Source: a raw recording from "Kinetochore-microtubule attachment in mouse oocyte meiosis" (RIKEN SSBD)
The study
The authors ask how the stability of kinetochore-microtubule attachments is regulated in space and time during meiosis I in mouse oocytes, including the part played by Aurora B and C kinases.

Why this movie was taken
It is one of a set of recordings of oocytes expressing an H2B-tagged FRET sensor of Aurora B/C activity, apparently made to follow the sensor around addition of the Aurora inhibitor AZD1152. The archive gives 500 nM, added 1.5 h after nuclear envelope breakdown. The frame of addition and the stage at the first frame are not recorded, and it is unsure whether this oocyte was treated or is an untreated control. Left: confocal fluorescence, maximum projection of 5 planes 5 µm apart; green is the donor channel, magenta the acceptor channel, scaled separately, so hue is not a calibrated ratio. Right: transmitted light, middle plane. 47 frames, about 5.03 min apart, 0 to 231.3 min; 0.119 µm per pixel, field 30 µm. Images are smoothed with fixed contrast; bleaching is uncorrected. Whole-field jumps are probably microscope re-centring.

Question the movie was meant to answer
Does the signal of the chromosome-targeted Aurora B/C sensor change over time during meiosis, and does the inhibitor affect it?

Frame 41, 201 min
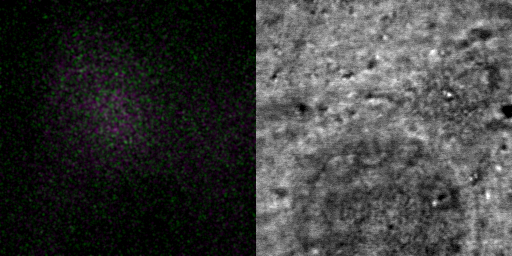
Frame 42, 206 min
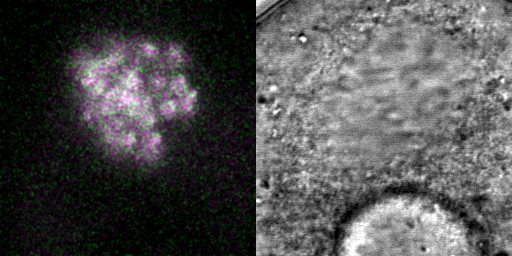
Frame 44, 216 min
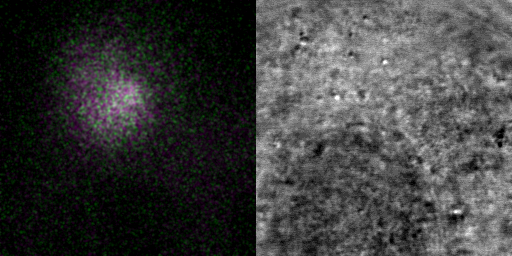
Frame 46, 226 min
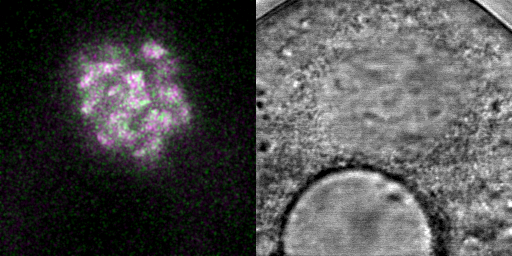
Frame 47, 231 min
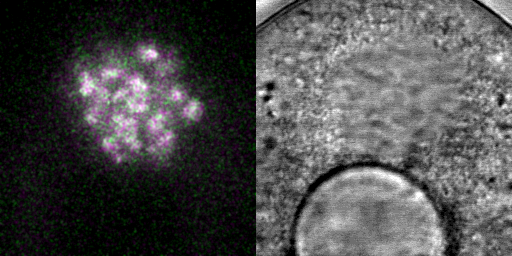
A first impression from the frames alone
The curvature of the oocyte outline suggests the spindle has approached the cortex along the optical axis. Seen: the oocyte edge enters view at 206 min. By 226-231 min it cuts both corners of the 30 µm field as a strongly curved arc. By eye from the contact sheets, it fits a circle of very roughly 18-20 µm radius, and the 206 min arc looks flatter. Known: a mouse oocyte has a radius of roughly 35-40 µm, and its spindle moves to the cortex late in meiosis I. Inference: the late middle plane probably cuts a small cap of the oocyte, with the in-focus chromosomes only several µm beneath its upper or lower surface. This would fit spindle migration mostly in depth, with a more end-on spindle. It weakens the notes' reading that the chromatin did not approach the cortex, because that used only the 7 µm lateral distance. A local cortical bulge, a misshapen oocyte or simple rolling are alternatives.

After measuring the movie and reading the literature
Curved egg edge does not reveal spindle depth
The edge of this mouse egg is more curved than a whole egg should be, but three of three sister eggs also have a tightly curved edge (one just as tight) and push out a polar body or bulge at that visible edge, so the curve alone does not show that the chromosomes moved up or down towards the surface.

The depth of the chromosomes, which would decide the question, cannot be measured in any of the four movies: fluorescence is a maximum projection, transmitted light is one plane, and the record holds no z log. What can be tested is whether outline curvature is evidence for depth.

Late in meiosis I the mouse spindle moves to the cortex and a polar body is pushed out. The first reader saw an outline too curved for an oocyte of 35-40 µm radius and proposed a cap-like section after migration along the optical axis.

The curvature is real in two frames of one oocyte: 21.0 and 21.8 µm (CIs 20.2-22.7 together). Forcing 36 µm triples the residual, and synthetic edges are recovered with little bias but rare failures. The transmitted plane is not projected, so projection did not create the edge; cropping did remove its crown, so a circle is assumed. Flattening at 206 min is not confirmed. Chromatin stays 14.2-14.9 µm from the edge from 206 to 231 min, and re-centring explains part of its entry.

Small radii occur in 3 of 3 sister oocytes, but only L21 (1 of 3) matches, at 19.9-22.1 µm. L15 is flatter, about 25 µm, and L20 irregular, 20-28.5 µm. All three form a protrusion or polar body at the visible edge; L21 does so 10-15 min after its matching radius. In L15 the radius stays at 24.6-26.6 µm across focus states of an oil droplet, whereas a steep cap would change by 5-10 µm for a 5 µm shift. The actual shifts are unknown, and a protrusion seen in projection does not prove mid-depth.

Within the main movie, the droplet's interior dims from 215 to 140 and its rim sharpens, as near mid-depth in L15. The chromatin plane thus approached the droplet's level, against a simple escape to a cap, though the droplet itself moves: its bearing swings from 18 to 102 degrees. A deeper-centred droplet still fits a cap.

In the reader's favour, the main radius is below most L15 fits, and chromatin turns from a band (axis ratio 3.34) to a round field (1.12). The latter suggests a more end-on plate, but it was largely complete by 96 min, over 100 min before the edge appeared, and inhibitor status is unknown.

So the curvature is genuine but non-specific (4 of 4 oocytes under 30 µm). Axial approach remains possible, about 15%. Cause is untested; nothing biologically new remains beyond PMC6168559.

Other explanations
1) Small cap, chromosomes several µm below the top or bottom surface (the reader's idea): about 15%. For: a 21-22 µm section of a 38 µm sphere lies about 31 µm off centre, 6-7 µm from the pole; main R is smaller than L15's; the plate looks end-on. Against: L21's matching radius before a protrusion at the visible edge; the droplet interior falls from 215 (frame 36) to about 140 (frames 46-47) with a sharper rim, so the chromatin plane approached the droplet's mid-depth. A droplet of section radius 8.6-9.2 µm fits such a cap only if its centre lies about 4-7 µm deeper (a check plus inference): possible, so not a refutation.
2) Local cortical bulge: about 10% as sole cause. For: protrusions form in 3 of 3 other oocytes. Against: no notch or shoulder in the main movie, but the crown is out of view.
3) Fitting error: about 5%. Typical synthetic fits are good, with rare failures.
4) Rolling: explains entry into view, not curvature. For: the droplet's bearing from chromatin swings from 18 to 102 deg over the movie at a nearly constant 20-23 µm until the end (17.0 µm in frame 46), and plate axis turns 0 to about 50 deg by 75 min. Droplet or spindle drift could do the same.
5) Re-centring explains part of the entry.

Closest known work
Nearest: PMC6168559 (opened in passages): mouse MI spindles move to the cortex before anaphase; protrusion follows; orientation and midzone-to-cortex distance measured (7.1 µm non-perpendicular, 23.8 µm perpendicular). Same: spindle-cortex geometry in live MI oocytes. Differs: direct measurement, no outline-radius inference. What is left as new: only a methodological caution that outline radius is a poor depth gauge in these movies; no new biology.
PMC3690527 (opened in passages): protrusion and actin cap over chromosomes. PMC8448345 (opened, no match for curvature/bulge/optical terms). PMC7363986 (opened in passages): Aurora B/C context. PMC4728387 (abstract only): mouse oocyte 70-80 µm, supporting R of 35-40 µm.

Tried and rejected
Radius change from 206 to 231 min: not measurable. My first claim that the fit is biased upwards came from one synthetic run and was withdrawn after 25 seeds per radius. Droplet-in-cap geometry as a refutation: not decisive. Outline in defocused frames 41, 44, 45: too blurred to fit. L21 frames 33 and 37: mistraced or too short. L15 redone with a seed search. L20 as a clean circle: rejected, fits vary 20.0-28.5 µm.

